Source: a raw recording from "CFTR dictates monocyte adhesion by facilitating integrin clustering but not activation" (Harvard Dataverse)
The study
The authors ask how the chloride channel CFTR, mutated in cystic fibrosis, affects monocyte adhesion through integrins. Flow-chamber recordings were made on three days, with or without the chemokine CCL2 and with 0, 10 or 50 µM CFTR inhibitor.

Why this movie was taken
It is one of many fields recorded to compare these conditions; it was not picked for any event and may be uneventful. Here the cells had 50 µM CFTR inhibitor (compound and timing not recorded) and, judging from the folder label, no CCL2. The monocytes' source is not recorded for this assay. The paper describes a chamber coated with P-selectin and ICAM-1. Single panel, greyscale transmitted light with DIC-like relief; nothing is fluorescent, so integrins cannot be seen. Dark bands at top or bottom appear to be channel walls. Flow is inferred to run right to left; shear stress and time since flow began are unknown. 30 raw frames, 0.1 s apart (inferred), 0 to 2.9 s; about 0.97 µm per pixel (inferred), field about 500 µm wide. No registration or shading correction. 'Adherence' names the assay, not each cell's behaviour. Cell density varies between fields, and one short field cannot show an inhibitor effect.

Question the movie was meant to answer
How do monocytes given CFTR inhibitor without CCL2 behave on the coated surface under flow, and which cells move or stay in place over about 3 s?

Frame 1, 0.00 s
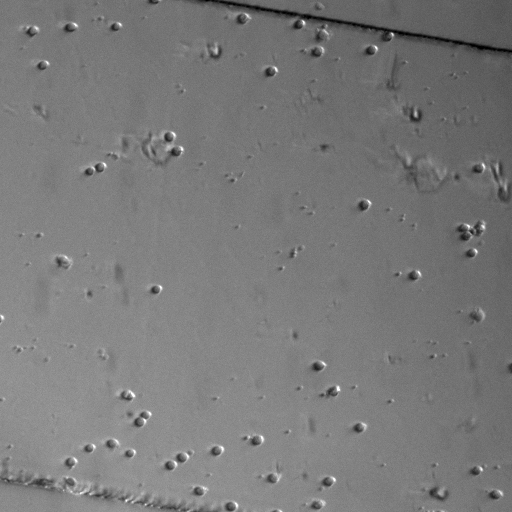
Monocytes leave the blood by first catching on the vessel wall and then gripping it. In this chamber P-selectin and ICAM-1 stand in for inflamed endothelium. From other work, PSGL-1 on the monocyte forms fast, short-lived bonds with P-selectin that let the cell roll under flow. The integrins LFA-1 and Mac-1 can then hold ICAM-1, but firm arrest usually needs inside-out signalling, such as CCL2 acting through CCR2, to raise their affinity. Here CCL2 is apparently absent and CFTR is inhibited, so the experiment asks whether monocytes hold on without that chemokine, and whether CFTR activity influences their grip.

At this moment a few dozen monocytes lie sparsely between the channel walls, mostly singly, with several touching pairs and one small cluster. Most are smooth and round, about 10–13 µm across, with no broad lamellipodium, so they have not visibly spread. A few have rougher outlines and may be activated, damaged or dying. The much smaller particles could be platelets or cell fragments, and the irregular flattened patches are probably residue on the coating.

Roundness fits rolling, tethered, firmly arrested or merely settled cells alike. One frame cannot separate these; displacement along the inferred flow over the coming seconds will help.

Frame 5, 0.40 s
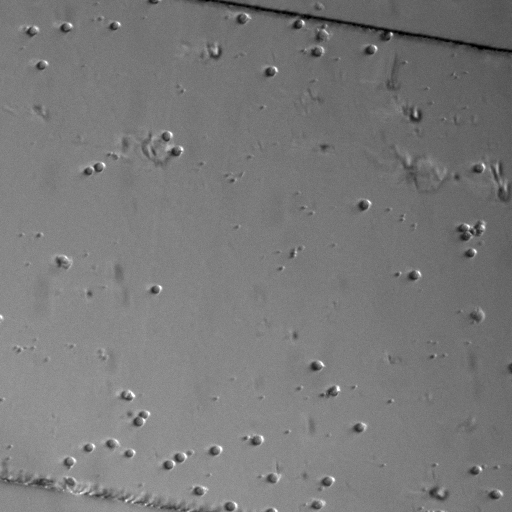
The monocytes now separate into two behaviours: some hold their place, while others creep downstream. In this 0.4 s many round cells shift about 0.5–2 µm in the inferred flow direction, roughly 1–5 µm/s. A few go faster: one near the upper wall and one at the lower edge move about 4 µm, close to 10 µm/s. The stage is not drifting, because residue, small particles and several monocytes, including the small cluster, stay put. On the large residue patch, one monocyte advances about 3 µm while its neighbour does not move.

Such slow travel close to the surface fits rolling on P-selectin, where PSGL-1 bonds form at the front and break at the rear. Cell rotation cannot be resolved, though, and shear is unknown, so weakly held cells pushed by slow flow remain possible. The stationary cells may be held by integrin–ICAM-1 bonds without added CCL2, but selectin tethers, nonspecific sticking or a brief pause could look the same over so short a time.

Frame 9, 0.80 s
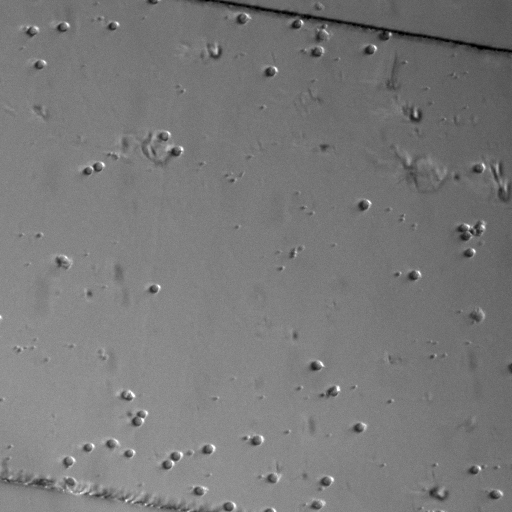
The monocytes keep to their two behaviours, and at least one rolls unevenly, as expected if only a few bonds hold it at any instant. Near the lower wall, one round cell travels about 7 µm downstream, averaging roughly 17 µm/s. More than half of that comes in a single jump of about 3.7 µm between 0.5 and 0.6 s, after which it slows. Probably a trailing P-selectin–PSGL-1 tether gave way before others took the load; in neutrophils rolling on P-selectin, the break of one tether produces just such a forward microjump (PMC4928115). Just downstream, a second monocyte moves about 4 µm, leaving behind a small particle fixed to the coating and closing on a slower neighbour. Cells so close together probably feel similar flow, so their different speeds point to differences in grip.

On the residue patch, the mobile monocyte advances another 2 µm while its neighbour again stays put, so that contrast has lasted 0.8 s. Several isolated cells and the cluster also hold still. Their grip outlasts a very brief pause, but integrin-mediated arrest remains unproven. No monocyte visibly detaches or spreads.

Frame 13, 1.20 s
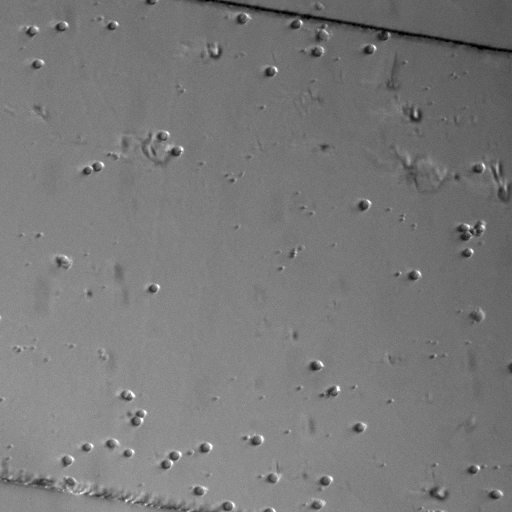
The fast monocytes are braking while still travelling, the stop-and-go motion expected when a few short-lived bonds carry each cell. Near the lower wall, the cell that covered about 7 µm in the last interval now advances only about 3 µm, spread fairly evenly and without another large jump. The monocyte just downstream drops from about 4 to about 1 µm. It now creeps at roughly the same pace as the neighbour it had been approaching, so it may be held by new P-selectin tethers or hindered by contact. The mobile cell on the residue patch also slows, to about 1 µm.

A general dip in flow could contribute, because several cells slow together, but other monocytes move about 2 µm, including the one beside the stationary cluster, which doubles its pace. Several isolated cells and that cluster have now held for 1.2 s. This favours a firmer hold, though without showing whether integrins provide it. The slowed cells have not stopped long enough to count as arrested.

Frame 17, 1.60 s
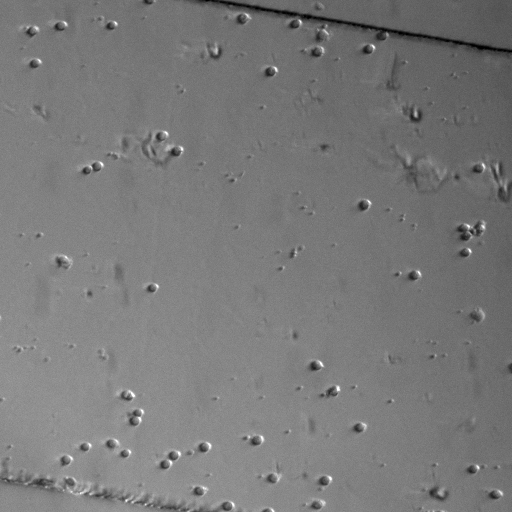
The monocytes keep moving in separate, uncoordinated steps, which points to local differences in bond loss rather than one shared change in flow. Near the lower wall, the formerly fast cell brakes again, from about 3 to about 1 µm per 0.4 s, while a smaller monocyte downstream, nearly still at first and creeping slightly by 1.3 s, jumps about 1.7 µm between 1.4 and 1.5 s, making about 3 µm over the interval, and then almost pauses. Probably its load-bearing P-selectin–PSGL-1 tethers failed and new ones caught it. Close neighbours do not share the jump. This weakens the general dip in flow suggested earlier.

A touching pair also creeps 2–3 µm, its upper cell closing on a small particle fixed to the coating. The two may be coupled by contact, but their tethers cannot be seen. Right beside this pair, a rougher-outlined cell holds its place, as do the cluster and many isolated monocytes, now for 1.6 s. Similar flow with different outcomes favours differences in grip, but still cannot distinguish integrins from nonspecific sticking.

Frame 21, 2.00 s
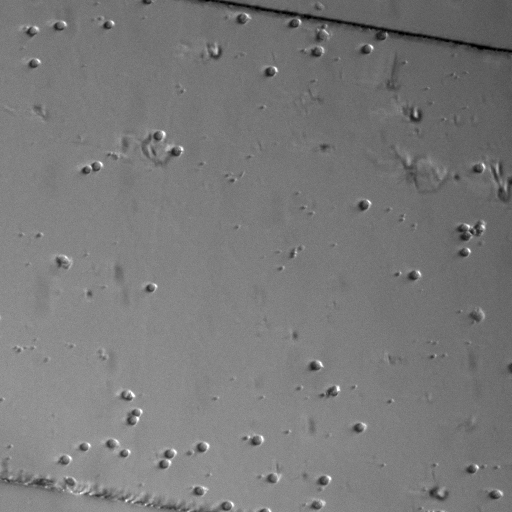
The rolling monocytes again take turns slipping, and a cell that had nearly stalled near the lower wall breaks loose. Touching its slower neighbour, it barely moves until 1.7 s, then advances about 4 µm by 2.0 s, with a brief speed near 18 µm/s, while the neighbour shifts only about 1 µm. Probably a load-bearing P-selectin–PSGL-1 tether at its rear failed. The pair's unequal motion shows that the cells are not rigidly joined, so contact may have slowed this cell earlier but did not lock it in place. Farther downstream by the lower wall, another mover turns as it travels: a small protrusion or attached particle swings from its flank toward its leading side, which favours rolling over sliding for that cell.

The formerly fast cell upstream keeps creeping, about 2 µm, without arresting. On the residue patch, the mobile monocyte picks up again to about 2.5 µm beside its stationary partner, a contrast now 2 s old. At the upstream border another monocyte edges gradually into view, already in contact with the surface by its slow pace. The cluster and many isolated cells also still hold. Stable holding therefore coexists with rolling, apparently without added CCL2, but whether integrin–ICAM-1 bonds or nonspecific sticking provides it remains open.

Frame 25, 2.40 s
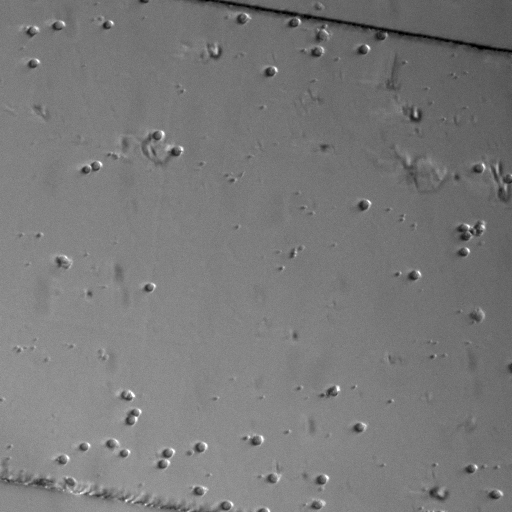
A monocyte that had almost stopped has lost its grip on the coating and been swept off by the flow, the first clear detachment in this movie. The round, isolated cell in the lower half of the channel creeps at only about 1 µm/s through 2.2 s. At 2.3 s it leaves partway through the exposure: a faint ghost remains at its place, and a thin streak about 130 µm long runs from it downstream. By 2.4 s the ghost is gone and the streak continues to the downstream edge. It shows no gradual acceleration first, so its last load-bearing bonds probably failed almost together, each loss overloading the rest. Near-stillness was therefore not irreversible arrest.

The freed cell travels at roughly 2 mm/s, several hundred times faster than the creepers. That weakens my earlier idea that slow flow merely pushes loosely held cells: the creepers must be strongly braked by the surface, as in rolling.

Meanwhile the monocyte arriving at the upstream border moves almost fully into view and slows, and others creep about 0.5–3 µm while the cluster holds. One loss says nothing specific about CFTR inhibition.

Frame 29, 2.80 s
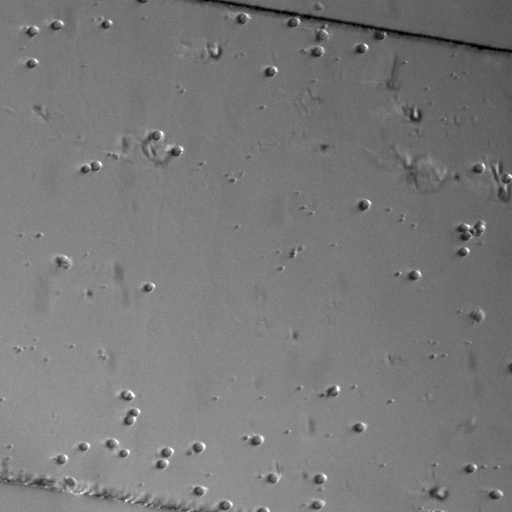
The monocytes settle back into slow, small-step travel, with no further loss, so the detachment at 2.4 s was not the start of a general release. The movers advance only about 0.3–2 µm in 0.4 s, or roughly 1–5 µm/s. These include the former fast cell near the lower wall, a touching pair downstream of it whose cells shift by similar amounts, and an isolated cell near the upper wall. Probably P-selectin–PSGL-1 bonds are turning over at their rear without an abrupt tether failure.

The monocyte beside the cluster, which crept earlier, now stays within about half a micrometre, so a cell can switch from moving to nearly pausing. On the residue patch, one cell again creeps while its partner holds. The cluster and many isolated cells have held for 2.8 s without visibly spreading. Thus rolling-like travel and stable holding coexist, apparently without added CCL2. Whether integrins provide the hold, or CFTR inhibition changes it, needs comparison fields and integrin blockade.

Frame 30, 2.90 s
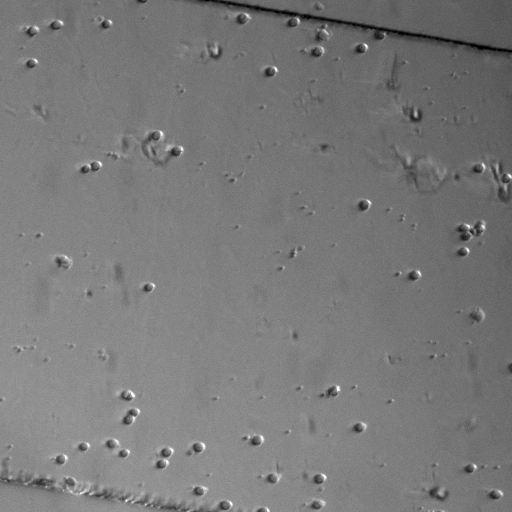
The monocytes end the recording as two coexisting groups of similar size, and this last 0.1 s adds no new behaviour. About half hold their place, including the small cluster, while most of the others, among them the mobile cell on the residue patch and several near both walls, shift about 0.1–0.8 µm downstream. The steps are small, but the holding cells stay fixed to well under a tenth of a micrometre, so the creeping is real. No cell visibly detaches, newly settles or spreads.

Over 2.9 s, then, these CFTR-inhibited monocytes crept in uneven steps, held still, or, in one case, abruptly let go, apparently without added CCL2. Short-lived P-selectin–PSGL-1 bonds probably account for the stepwise travel. The steady cells might be held by integrin–ICAM-1 bonds, but several selectin tethers or nonspecific sticking could also last this long. Lasting arrest would need longer recording, and any CFTR effect needs comparison with untreated and CCL2-treated fields.

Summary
In vessels, selectin bonds brake monocytes and let them roll, and activated integrins can then hold them. Here P-selectin and ICAM-1 replace endothelium, apparently without CCL2. From 0 to 2.9 s, roughly half the monocytes travelled downstream parallel to the walls, about 4–18 µm each (1–6 µm/s on average), while a similar number held within about half a micrometre. The movers advanced in uneven, uncoordinated steps: one near the lower wall jumped about 4 µm at 0.5–0.6 s and then braked, and its downstream neighbour slipped at 1.7–2.0 s. Turnover of P-selectin–PSGL-1 tethers probably explains this; in neutrophils, loss of one tether gives such a jump (PMC4928115). Bonds are invisible, but one mover visibly turned, its small protrusion swinging from flank to front over about 9 µm of travel. One monocyte crept about 2 µm in the first half second, then only about 1 µm more by 2.2 s, broke free at 2.3 s and was swept out of the field at roughly 2 mm/s. Another slid slowly into view at the upstream edge from about 1.7 s and stayed on the surface. No cell visibly spread.

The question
Partly answered. Given CFTR inhibitor, apparently without CCL2, the monocytes divided between slow, rolling-like travel and holding in place. Comparing 0.00 with 2.90 s shows this best: movers include several near both walls, two touching pairs and one cell on the residue patch, while its patch neighbour, the small cluster and many isolated cells stayed put. The monocyte beside the cluster moved, then nearly stopped after 2.4 s. The freed cell went several hundred times faster than the creepers, so the surface was braking them. Two same-day fields without inhibitor or CCL2 also contained both groups in broadly similar shares, so the division does not require the inhibitor; so few fields cannot show whether CFTR inhibition shifts it. The movie cannot show whether integrins, selectin tethers or nonspecific sticking hold the stationary cells, or whether holding lasts beyond 3 s. P-selectin alone can extend nearby neutrophil integrins within sub-seconds (PMC9692129), so some integrin grip without CCL2 is plausible.

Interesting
1. The rough-outlined monocytes all appear to hold, while the movers are smooth and round. Roughness could mark activation, with more adhesive integrins, or dying cells that stick nonspecifically. I am moderately sure of the association, which rests on about five cells, and unsure of the cause. Viability dye, activated-β2 antibody and integrin blockade would test it.

2. One monocyte almost stopped for well over a second, then was released within 0.1 s and carried off as a streak. Its few remaining bonds may have failed in a cascade. I am sure of the loss and that the flow took it. No passing cell was seen to strike it, though small debris could have. Faster imaging at several known shear stresses, with and without P-selectin or integrin blockade, would test the cascade.

3. The new monocyte near residue at the upstream edge crossed the border gradually, quickest at about 1.9–2.1 s, then moved only about 2–3 µm from 2.4 to 2.9 s. It therefore rolled or crept in already held by the surface, rather than being freshly caught within view; where it was first captured is unknown. A wider upstream view and uncoated or residue-free controls would show whether residue promotes capture.

